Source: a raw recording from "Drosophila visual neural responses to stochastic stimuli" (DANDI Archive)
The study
The authors altered ion channel expression in single cell types of the fly motion-detection circuit and imaged neurons by two-photon microscopy in living flies viewing visual stimuli, to ask how the timing of excitatory and inhibitory inputs relates to the speed tuning of motion detection. Mi1 is an excitatory medulla input to the direction-selective T4 cells.

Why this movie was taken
It is one of many recordings of Mi1 in control flies and flies with altered potassium channels, collected to measure response dynamics. This female carries a dominant-negative Shaker potassium channel in Mi1. The single panel shows GCaMP6f in Mi1 neurons of the optic lobe (brighter when calcium rises; 930 nm excitation). The excerpt covers raw frames 1449-2228 of 11576, four averaged per frame, about 0.31 s apart, 0 to 59.69 s, using the stated 13 Hz (a series header says 3 Hz, taken to be an error). Contrast is fixed, with 1 px smoothing and 2x enlargement. Frames appear already motion-corrected, so black margins and jumps may occur; bleaching is uncorrected. Scale, orientation and the stimulus during the clip are not recorded. Horizontal stripes or uniform flicker are probably stray stimulus light. The excerpt was not chosen for its content and may be uneventful.

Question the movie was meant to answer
Does Mi1 calcium fluorescence change over time during a session with visual stimuli in this genotype, and if so where and how fast?

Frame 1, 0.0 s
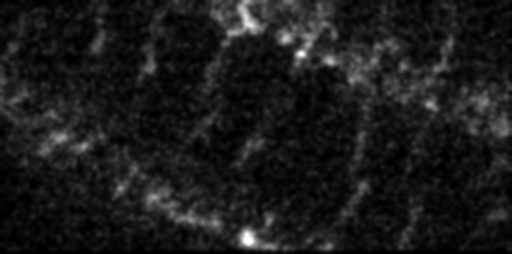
Mi1 neurons repeat once per column across the fly medulla, so the optical section cuts a row of them: two bands of arbors and varicosities, joined by thin, roughly parallel neurites crossing a nearly dark layer. From known anatomy, Mi1 branches in layers M1, M5 and M9-10. Neurites continue past the upper band, so it is probably the middle level, M5. Nothing labelled lies beyond the lower band, which is then probably M1; a control fly of the same set has cell bodies beyond its matching band. Without a recorded orientation M9-10 remains possible. Mi1 receives lamina input, mainly from L1, depolarizes when its patch of visual space brightens, and excites T4 dendrites in M10. T4 compares this signal with differently timed inputs to detect motion direction, so Mi1's response speed matters.

Shaker carries a fast, inactivating potassium current that opposes depolarization. The dominant-negative subunit should weaken it in Mi1, perhaps making responses larger or longer. GCaMP6f reports the resulting calcium, with the indicator's own kinetics adding delay.

At the start, the population shows moderate, patchy fluorescence. Several neurites between the bands can already be traced, although the one in the close-up descending from a brighter varicosity is barely above noise. A few terminals and branch points stand out in both bands. They may hold more calcium, or simply more indicator or better focus; only changes over time can separate these.

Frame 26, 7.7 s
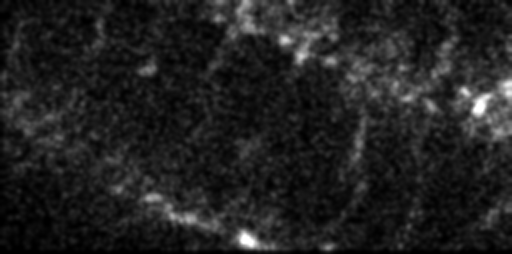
One varicosity in a group of neighbouring Mi1 arbors, at the end of the upper band, gains GCaMP6f signal ahead of the rest of the population. It is faint at first, brightens slightly at 1.5 and 2.5 s, and falls back to its starting level by 3.1 s. Between 3.4 and 4.0 s it more than doubles, and then stays bright, with dips, to 7.7 s. Both bands and their connecting neurites dim to a low at 3.1 s and recover only modestly by 4.0 s; by 6.5-7.7 s most are back at or above their starting level, though the far end of the lower band stays weaker than at the start.

Because this varicosity brightens so much while the others barely change, bleaching or a uniform light change cannot explain it. Mi1 is retinotopic, so sustained calcium in one or a few columns would fit local brightening in their part of visual space. However, the varicosity also sharpens and changes shape, so a small axial shift bringing it into focus is a real alternative. The main step takes two frames, which GCaMP6f can follow, and without stimulus timing it cannot be attributed to reduced Shaker current.

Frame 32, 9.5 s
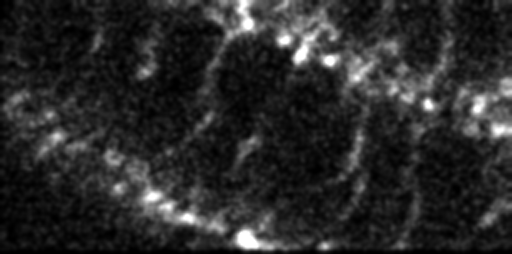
Mi1 neurons across many columns gain GCaMP6f signal almost together, in both arbor layers and in the neurites between them. After a small peak at 8.0 s the population dims to about 8.6 s, recovers modestly by 9.2 s, then brightens by more than half in the final 0.3 s step. Rows of varicosities stand out at 9.5 s, and a neurite that was broken and faint can be followed across much of the intervening layer.

The dark tissue between neurites stays dark, which argues against stray light adding a uniform signal. A widespread luminance increase reaching Mi1 through L1 could depolarize many columns at once, and GCaMP6f is fast enough to report it. However, the sharper outlines also fit the brain moving into focus or staying stiller during frame averaging, and one bright frame cannot decide.

The main varicosity of the earlier end cluster hardly takes part: it is already bright and stays about the same, while a neighbour brightens by half. That mismatch fits either column-specific activity or a shifted focal plane.

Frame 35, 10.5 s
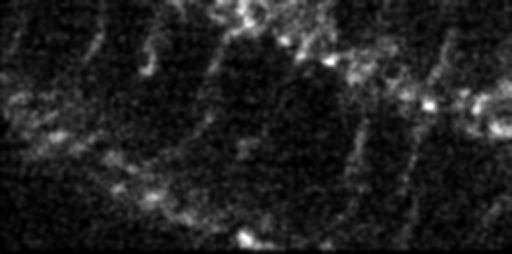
Mi1 neurons begin to lose the shared rise, and columns lose it at different times. GCaMP6f falls by about a quarter in the upper band and a third in the lower band by 10.5 s. In the lower band, the varicosities beside the isolated one have lost half their signal by 10.5 s, whereas those at the band's far end are at their brightest at 10.2 s. In the upper band, the end cluster's main varicosity weakens while the terminal in the close-up and the main branch point hold their signal to 10.2 s.

Because each band contains both early-falling and late-falling sites, separate groups of columns explain the pattern better than different calcium handling in the two layers. Columns viewing different parts of visual space could lose their drive at different times, with clearance and GCaMP6f's decay shaping each fall; half-decay is about 0.4 s in fly larval motor boutons [PMC4846379]. Bleaching would not be so sudden or so uneven. Tissue movement probably contributes, since a short neurite segment between the bands loses its elongated outline while neurites beyond the upper band stay visible or sharpen. Slowed decay from reduced Shaker current cannot be judged here.

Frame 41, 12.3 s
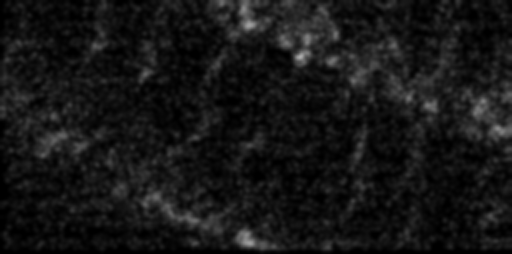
Mi1 signal falls again across the population, interrupted by one brief rebound. Both arbor layers and most neurites dim to a low near 11.1 s. At 11.4 s they brighten together in a single 0.3 s step, with the isolated varicosity in the lower band and the terminal in the close-up becoming very bright. Most of that gain is gone by 11.7 s, and by 12.3 s the population is dimmer than at 10.5 s.

This second shared pulse, about 2 s after the one at 9.5 s, fits many columns driven by a common, changing luminance. GCaMP6f can rise this fast, but with a half-decay of about 0.4 s in fly larval boutons [PMC4846379] it should keep more than half of a gain over one step, and most of this one is lost. Brain movement through focus therefore probably contributes; varicosities and neurite segments also change outline between frames. The fast fall gives no sign of prolonged responses from reduced Shaker current.

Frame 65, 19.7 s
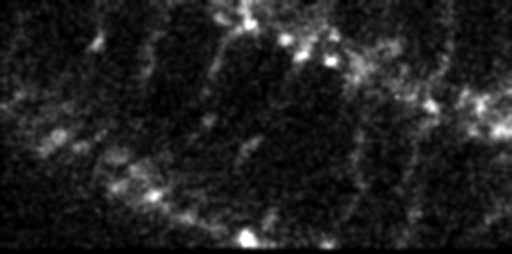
Mi1 neurons stay mostly at low calcium for about 6 s, broken by brief pulses, then GCaMP6f signal rises across many columns in both arbor layers. From 12.3 to 18.8 s the bands hold weak, patchy signal, except for short shared brightenings at 14.5 and 15.7 s that are clearest in the isolated lower-band varicosity. At 18.5 s the end cluster's main varicosity becomes very bright for one frame while most of the population has gained little. The lasting rise starts at 19.1 s. By 19.7 s varicosities are bright along the upper band and in the middle and far end of the lower band, but the stretch beside the isolated varicosity gains little. The recovery shows that the preceding low was not simply bleaching.

As at 9.5 s, the end cluster is bright before the wider rise, and this rise comes about 10 s after that one. A repeating stimulus reaching some columns first could produce both, although two rises do not establish a rhythm, and a tilted focal plane moving through the tissue could produce the same order. Focus probably contributes: one neurite leaving the brighter band sharpens, while two neurites below its other end gain little or fade.

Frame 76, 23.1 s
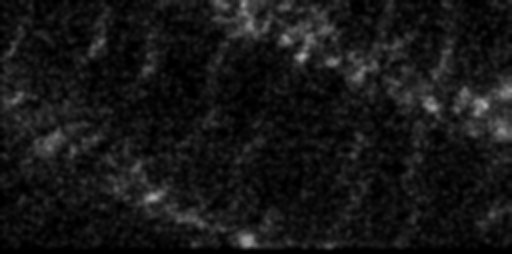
Mi1 neurons hold this calcium rise longer than the earlier pulses, then lose it gradually. GCaMP6f stays high in both arbor layers until about 20.9 s, with an arbor in the close-up peaking near 20.0 s. In the lower band, the bright varicosities in the middle of the row have faded by 21.5 s and the stretch beside the isolated one stays weak throughout, while the far end, the isolated varicosity and the end cluster's main varicosity stay bright until about 21.8 s. By 23.1 s nearly all are dim.

A staggered fall over about 2 s fits calcium clearing as drive to different columns ends at different times, slowed by GCaMP6f's decay. The main varicosities keep their positions and remain recognisable as they dim, so falling calcium is more convincing here than in the faster drops, although neurite outlines still vary enough that focus may contribute. The longer response could reflect a longer bright period. Weaker repolarization from reduced Shaker current is not needed to explain it, because a control fly of the same set also shows shared rises lasting several seconds.

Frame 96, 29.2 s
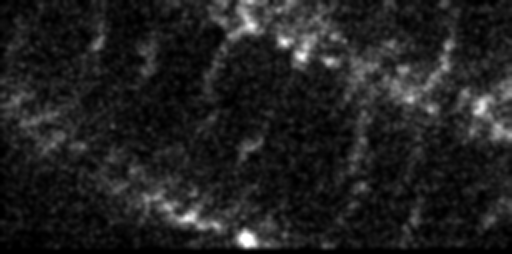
Mi1 neurons go through a brief shared pulse and then a longer shared rise. GCaMP6f recovers slightly at 24.0 s, mainly in the isolated varicosity at the end of the lower band, but drops to a low at 24.6 s. It then about doubles by 25.2 s in both arbor layers and several connecting neurites. Roughly half of that gain is gone one frame later, and the rest drains away by 27.1-27.4 s. Both layers brighten again at 28.0 s and, apart from a dip at 28.6 s, remain bright at 29.2 s. The end cluster's main varicosity and the lower-band stretch beside the isolated varicosity gain most, while the far end of the lower band gains little.

Many of the same varicosities return at the same positions. That favours repeated depolarization of the same columns, probably by shared luminance changes, over different tissue drifting into focus. The second rise is comparable to the first, so bleaching or lasting depletion of the response is not evident. Individual neurites differ, though: by 29.2 s one leaving the upper band and a short segment between layers have sharpened, while another is weaker than at 25.2 s. Focus therefore probably still contributes.

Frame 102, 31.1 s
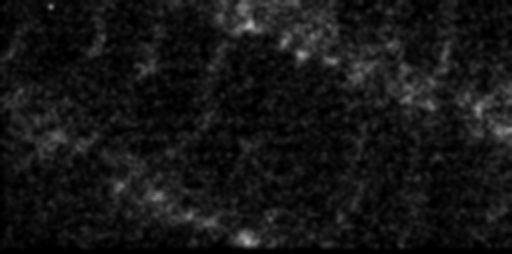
Mi1 neurons sustain this calcium rise for about 2 s in all, then lose it over roughly a second, and the most active columns change as they do so. After a slight dip at 29.5 s, GCaMP6f peaks at 29.8 s in both arbor layers and along several connecting neurites, then declines to a low at 30.8-31.1 s. In the lower band, varicosities beside the isolated one fade as others several columns away and at the far end peak at 29.8 s. In the end cluster, the main varicosity fades as its neighbour brightens.

The same changeover accompanied the rises near 10 and 20 s, so it recurs about every 10 s. A visual stimulus with that period, reaching one group of columns before another, would fit. A repeated tilt of the tissue at the same interval could do this too, since a neurite crossing toward the lower band fades at 30.2 s and sharpens again at 30.5 s as the arbors dim. The decline runs through several frames while the main varicosities remain recognisable, so calcium clearance after weakening drive, slowed by indicator decay, is a good reading of the later fall.

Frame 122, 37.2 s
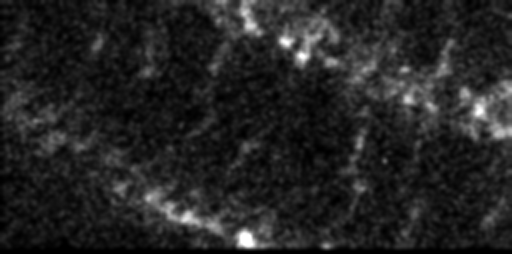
Mi1 neurons give one more brief shared pulse, stay mostly at low calcium for about 4 s, then climb into another shared rise that is still high at 37.2 s. At 31.4 s both arbor layers brighten for a single frame, with the isolated lower-band varicosity about doubling. Signal then sinks to its dimmest at 33.8-34.2 s. At 34.5 s the end cluster's main varicosity also about doubles, and the isolated varicosity brightens with it, while most upper-band arbors remain weak. By 36.3 s both layers and several connecting neurites have brightened, and many varicosities are brighter still at 37.2 s.

This climb over 2-3 s is slower overall than the one-step rise at 11.4 s, so GCaMP6f is not limiting it; it comes in steps, so the drive probably arrives in repeated bright periods. The end cluster again brightens early, as before 9.5 and 19.7 s, fitting earlier drive to those columns or a tilted plane moving through tissue. The lower band's far end gains little, so the rise is uneven. One crossing neurite changes from smooth to beaded between 36.3 and 37.2 s, so focus probably contributes.

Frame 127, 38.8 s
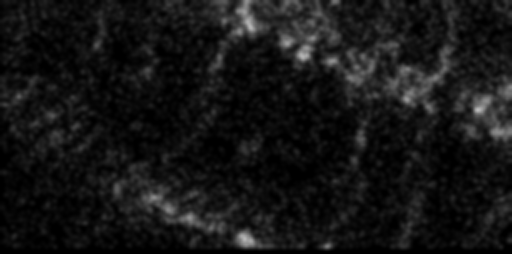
Mi1 neurons reach a peak in this shared calcium rise and then lose it in steps over about 1.3 s. GCaMP6f is highest at 37.5 s in both arbor layers and many connecting neurites and falls by 37.8 s. Over 38.2-38.5 s the isolated varicosity and the lower-band stretch beside it recover, but the upper band as a whole does not. Both layers then drop to their lowest of the interval at 38.8 s. The end cluster's main varicosity declines with no lasting rebound, so its early brightening is not matched by an early return of drive.

The main varicosities stay recognisable, which fits drive to many columns weakening, with a brief renewed input to some of them before calcium clears further. The last drop, within one 0.3 s step, removes about 40% of the lower band's signal, which is quick for GCaMP6f decay alone. At 38.8 s, neurites on both sides of the upper band remain traceable while its varicosities dim, so a small focal shift probably contributes, though slower clearance in neurites is possible. This stepped fall gives no clear sign of prolonged responses from reduced Shaker current.

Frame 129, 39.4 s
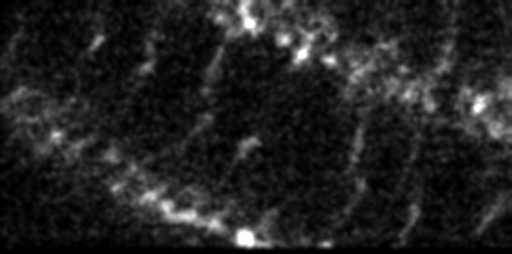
Mi1 neurons regain a strong GCaMP6f signal in one 0.3 s step, after dimming slightly further at 39.1 s. By 39.4 s both arbor layers have about doubled: the lower band's row of varicosities, its isolated end varicosity and the end cluster's main varicosity are all much brighter, and the lower band's far end, weak at 39.1 s, shows varicosities again. Gains along the upper band are broadly similar, and its neurites brighten too, but in the end cluster the main varicosity nearly doubles while its neighbour hardly changes.

This rise comes about 10 s after the one ending near 30 s. A renewed shared drive, stronger in some columns, could raise calcium this fast, as at 11.4 s. But the short segment between layers turns from a diffuse spot into a bent process with a thin tail, and several neurites sharpen, so returning focus or a stiller brain probably contributes. That makes calcium clearance a less secure explanation for the drop at 38.8 s, since calcium may have stayed partly raised while the tissue was out of focus.

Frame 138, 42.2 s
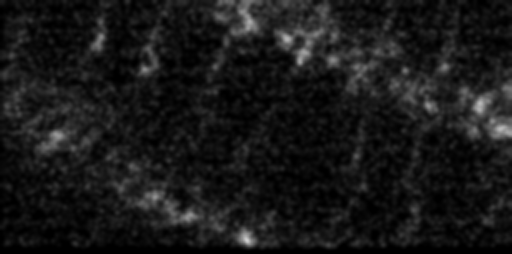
Mi1 neurons drive this shared calcium rise to its highest level so far at 39.7 s, then lose it over about 2 s in an uneven fall. GCaMP6f stays high in both arbor layers to 40.3 s, drops sharply by 40.6 s, recovers partly at 40.9 s and is low almost everywhere at 42.2 s. Partial recovery suggests renewed drive before calcium clears, although one-step changes again allow brief defocus.

The most active columns change once more. In the lower band, varicosities beside the isolated one peak at 39.7 s and fade by 40.3 s, while those at the far end peak at 40.0 s. In the end cluster, the main varicosity dims as its neighbour brightens, and that neighbour remains among the brightest sites at 42.2 s. This is the same changeover seen near 10, 20 and 30 s. A stimulus repeating every 10 s and reaching separate columns at different times would explain the regular interval well; a tilting focal plane would have to repeat just as regularly. Some movement is still likely, because the short segment between layers thins and almost vanishes while nearby neurites persist.

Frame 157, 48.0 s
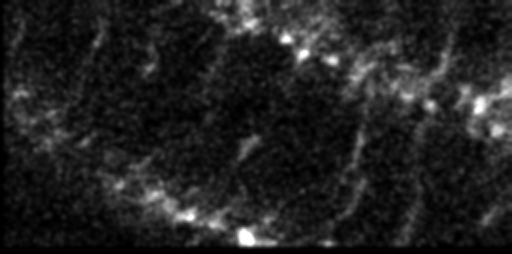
Mi1 neurons brighten briefly, fall to low calcium, then build into another shared rise. After a modest recovery at 42.8-43.1 s, GCaMP6f drops to a low across both arbor layers at 44.3 s. It is partly restored in one step in both layers by 44.9 s, stays at a middle level to about 47.4 s, and is higher at 48.0 s, when the isolated lower-band varicosity is again very bright.

At 44.9 s the end cluster's main varicosity is already near its brightest, together with the isolated varicosity, whereas its neighbour and most other arbors reach only about half of their level near 40 s. It dips at 46.2 s before recovering. Such early brightening also preceded the rises near 10, 20 and 40 s, so it follows the same roughly 10 s interval. A periodic stimulus crossing those columns first would fit, as would a recurrent tilt of the tissue. Focus still contributes: by 48.0 s the short segment between layers and the close-up neurite are sharp, yet a neurite leaving the upper band is weaker than at 43.1 s. The return to strong signal again argues against bleaching as the cause of the lows.

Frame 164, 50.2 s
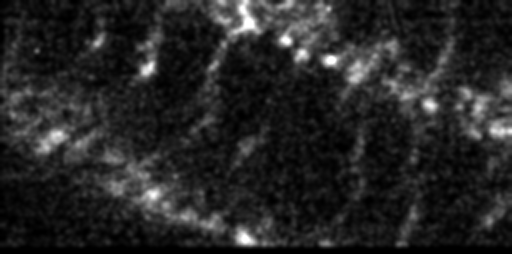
Mi1 neurons lose part of this shared calcium rise within about 0.6 s, regain it by 49.5 s, then fade unevenly. GCaMP6f falls by about a fifth in the upper band and a third in the lower band to a low at 48.6 s, recovers from 48.9 s and peaks at 49.5 s, when the lower band's row and isolated end varicosity are very bright. A brief lapse and return of drive to many columns would fit.

By 50.2 s the varicosities beside the isolated one have lost half their signal while arbors at the band's far end brighten, as does a neurite ending between the layers. In the end cluster the main varicosity has faded as its neighbour stays bright. The same switch came near 10, 20, 30 and 40 s, each time within about 1 s, so it follows a 10 s cycle. So regular a timing points to a periodic visual stimulus driving groups of columns in turn. Tissue movement on the same cycle is not excluded: varicosities shift very slightly with it, and the neurite below the upper branch point becomes clearer by 48.6 s while most arbors dim, so part of that low is probably focal.

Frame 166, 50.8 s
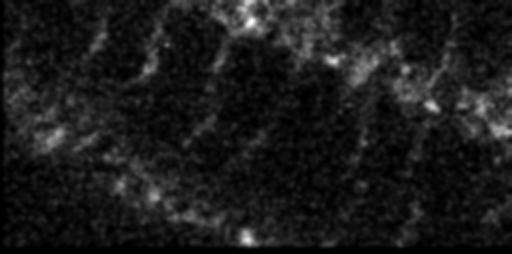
Mi1 neurons continue to lose GCaMP6f signal in both arbor layers, extending the fade from 49.5 s to a middle level. The order is staggered: varicosities beside the upper branch point and the arbors at the lower band's far end are already weaker at 50.5 s, whereas the branch point and the isolated lower-band varicosity stay bright until then and dim by 50.8 s. Falling drive followed by calcium clearance fits this two-step decline, with some columns perhaps losing input slightly earlier.

Clearance is probably not the whole cause. As the arbors dim, the distal part of the neurite below the branch point sharpens, and the neurite ending between the layers changes from a blunt bright tip to one with a thin, faint tail. The short segment between layers nearly disappears. Such unequal changes suggest that the tissue also moved slightly through focus, so this fall cannot give a reliable calcium decay time for Shaker-altered Mi1.

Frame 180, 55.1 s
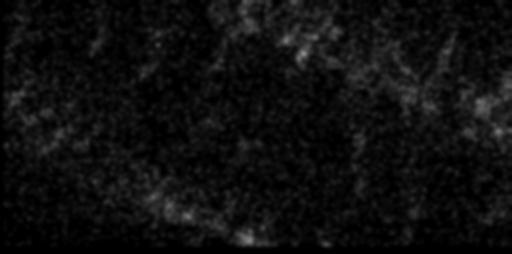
Mi1 neurons hold a middle level of shared calcium for another 1.5 s, then fall to a low broken by one weak rebound. GCaMP6f stays near its 50.8 s level in both arbor layers at 51.4 s and is stronger in several varicosities at 52.3 s, including the end cluster's main one. Most of this is lost by 52.9 s and it is low at 53.5 s. At 54.2-54.8 s the isolated lower-band varicosity, the stretch beside it and the end cluster's main varicosity recover partly, while the end cluster's neighbour, the lower band's far end and most upper-band arbors hardly change. By 55.1 s both layers are at their dimmest so far.

Weakening common drive followed by calcium clearance, with a small renewed input to some columns, fits this course. The columns that recover are those that brightened early before the previous shared rises, so their lead returns here, though weakly. Focus still matters: at 53.5 s the neurite below the upper branch point is smooth and continuous although the arbors have dimmed, and the short segment between layers blurs as the signal falls. The drop therefore probably mixes clearance with movement, and says little about Shaker.

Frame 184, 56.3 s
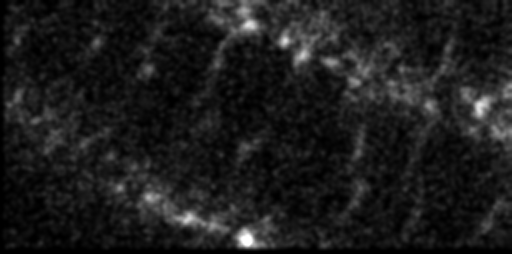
Mi1 neurons leave the low and enter another shared calcium rise, which comes in two steps. GCaMP6f remains low at 55.4 s, increases in both arbor layers at 55.7 s, falls back at 56.0 s, then climbs higher at 56.3 s. The isolated lower-band varicosity, the end cluster's main varicosity and the upper-band arbors follow this course together. Two closely spaced depolarizations from a common luminance input would fit, the second building on calcium not yet cleared.

The rise is uneven: the isolated and end-cluster main varicosities become bright, while the end cluster's neighbour gains less, the lower band's far end stays weak and diffuse, and a neurite beyond the upper band gains little. These are again the columns that tend to brighten early. Focus probably adds to the effect. Arbors blur at 56.0 s and sharpen at 56.3 s, when a long neurite below the upper band becomes traceable and the short segment between layers regains its bent outline. The brief dip is therefore not a secure measure of repolarization in Shaker-altered Mi1.

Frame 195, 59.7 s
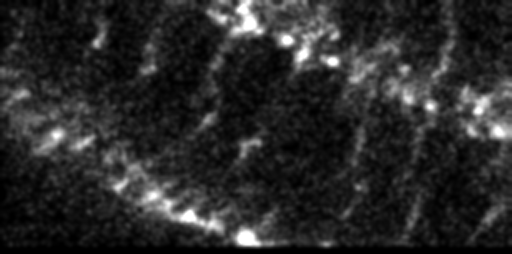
Mi1 neurons lose the rise at 56.3 s within about 0.6 s, so it was only a brief pulse. They stay at low to moderate calcium for over 2 s, then undergo a strong shared rise. GCaMP6f is weak in both arbor layers at 56.9 s, fluctuates to 58.5 s and is low again at 58.8-59.1 s. It about doubles by 59.4 s, when the end cluster's main varicosity and the lower-band stretch beside the isolated one lead, and by 59.7 s varicosities are bright along both bands, including the lower band's far end. Strong shared rises have now come near 10, 20, 30, 40, 50 and 60 s. A common drive repeating every 10 s and reaching nearly all columns would fit, and so strong a signal at the clip's end argues against serious bleaching.

The gain is larger in varicosities than in most neurites, as expected if calcium entry is concentrated in the arbors. However, the short segment between layers regains its bent outline and the close-up arbors resolve into separate branches, so better focus probably adds to it. Mi1 signal thus changes within 0.3-3 s on top of a 10 s cycle. A control fly of the same set shows a 10 s cycle too, so the rhythm does not depend on reduced Shaker current.

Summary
Mi1 neurons repeat once per medulla column. They receive lamina input, mainly from L1, depolarize when local luminance rises and excite T4 dendrites. Here GCaMP6f reports calcium in two Mi1 arbor layers, probably M1 and M5, and the neurites joining them. The signal follows a cycle of about 10 s. Strong rises shared by many columns come near 9.5, 19.7, 29.8, 39.7, 49.5 and 59.7 s, with lows near 3, 13-15, 24.6, 34, 44 and 53.5-55 s. Groups of columns differ in phase: the end cluster's main varicosity and the lower band beside the isolated varicosity are relatively bright during the seconds before each peak, and within about 1 s at the peak the far end of the lower band, the end cluster's neighbour and some upper-band arbors take over. Brief one-frame pulses (11.4, 14.5, 15.7, 25.2, 31.4, 56.3 s) and dips ride on this cycle. A periodic luminance drive, followed by calcium clearance and indicator decay, would fit. Neurites and a short segment between the layers also sharpened and blurred, so movement through focus probably contributed. Strong signal at 59.7 s argues against serious bleaching.

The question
The movie answers it largely. Mi1 fluorescence clearly changes over time, in both arbor layers and most strongly in varicosities. The 10 s cycle accounts for almost half of the upper band's variation. Rises take from one 0.3 s step (9.5, 11.4, 39.4 s) to 2-3 s (34.2-37.2 s), and falls from 0.3 s to about 2 s. The frames at 9.5, 39.7, 49.5 and 59.7 s, compared with 24.6, 33.8, 44.3 and 55.1 s, show this best; 20.9-23.1 and 29.8-31.1 s are the most convincing falls in calcium. Drops of 40-50% in one step are faster than expected from GCaMP6f decay alone (half-decay about 0.4 s in fly larval boutons [PMC4846379]), so some fast changes are probably movement. A control fly and another Shaker-altered fly, taken at the same point of their sessions, show a 10 s cycle in the same phase. The cycle is therefore probably locked to the stimulus and does not need reduced Shaker current. The stimulus record is missing, and one control fly cannot show whether Shaker changes response size or duration.

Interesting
1. Two groups of columns alternate every 10 s, switching near 10, 20, 30, 40 and 50 s. They probably view parts of the stimulus that brighten at different times. Varicosities shift very slightly on the same cycle, so stimulus-linked movement or tilt remains possible. Confidence is high for the rhythm, moderate for a visual cause. The stimulus record, receptive-field mapping and a calcium-insensitive red marker would test it.

2. The end cluster's main varicosity brightened before the wider population near 4, 18.5, 34.5 and 44.9 s, and weakly at 54.5 s, while its close neighbour peaked late. Confidence is high for the order, low for why two neighbours differ; they may belong to different columns, or one may lie nearer the edge of focus. Fast volumetric imaging could decide.

3. Many columns dimmed and recovered together within single frames (39.1, 40.6 s), with neurites changing outline. Small brain movements are the likely cause, perhaps with behaviour, but I am guessing. Imaging a red marker while recording the fly's movements would separate these from calcium.

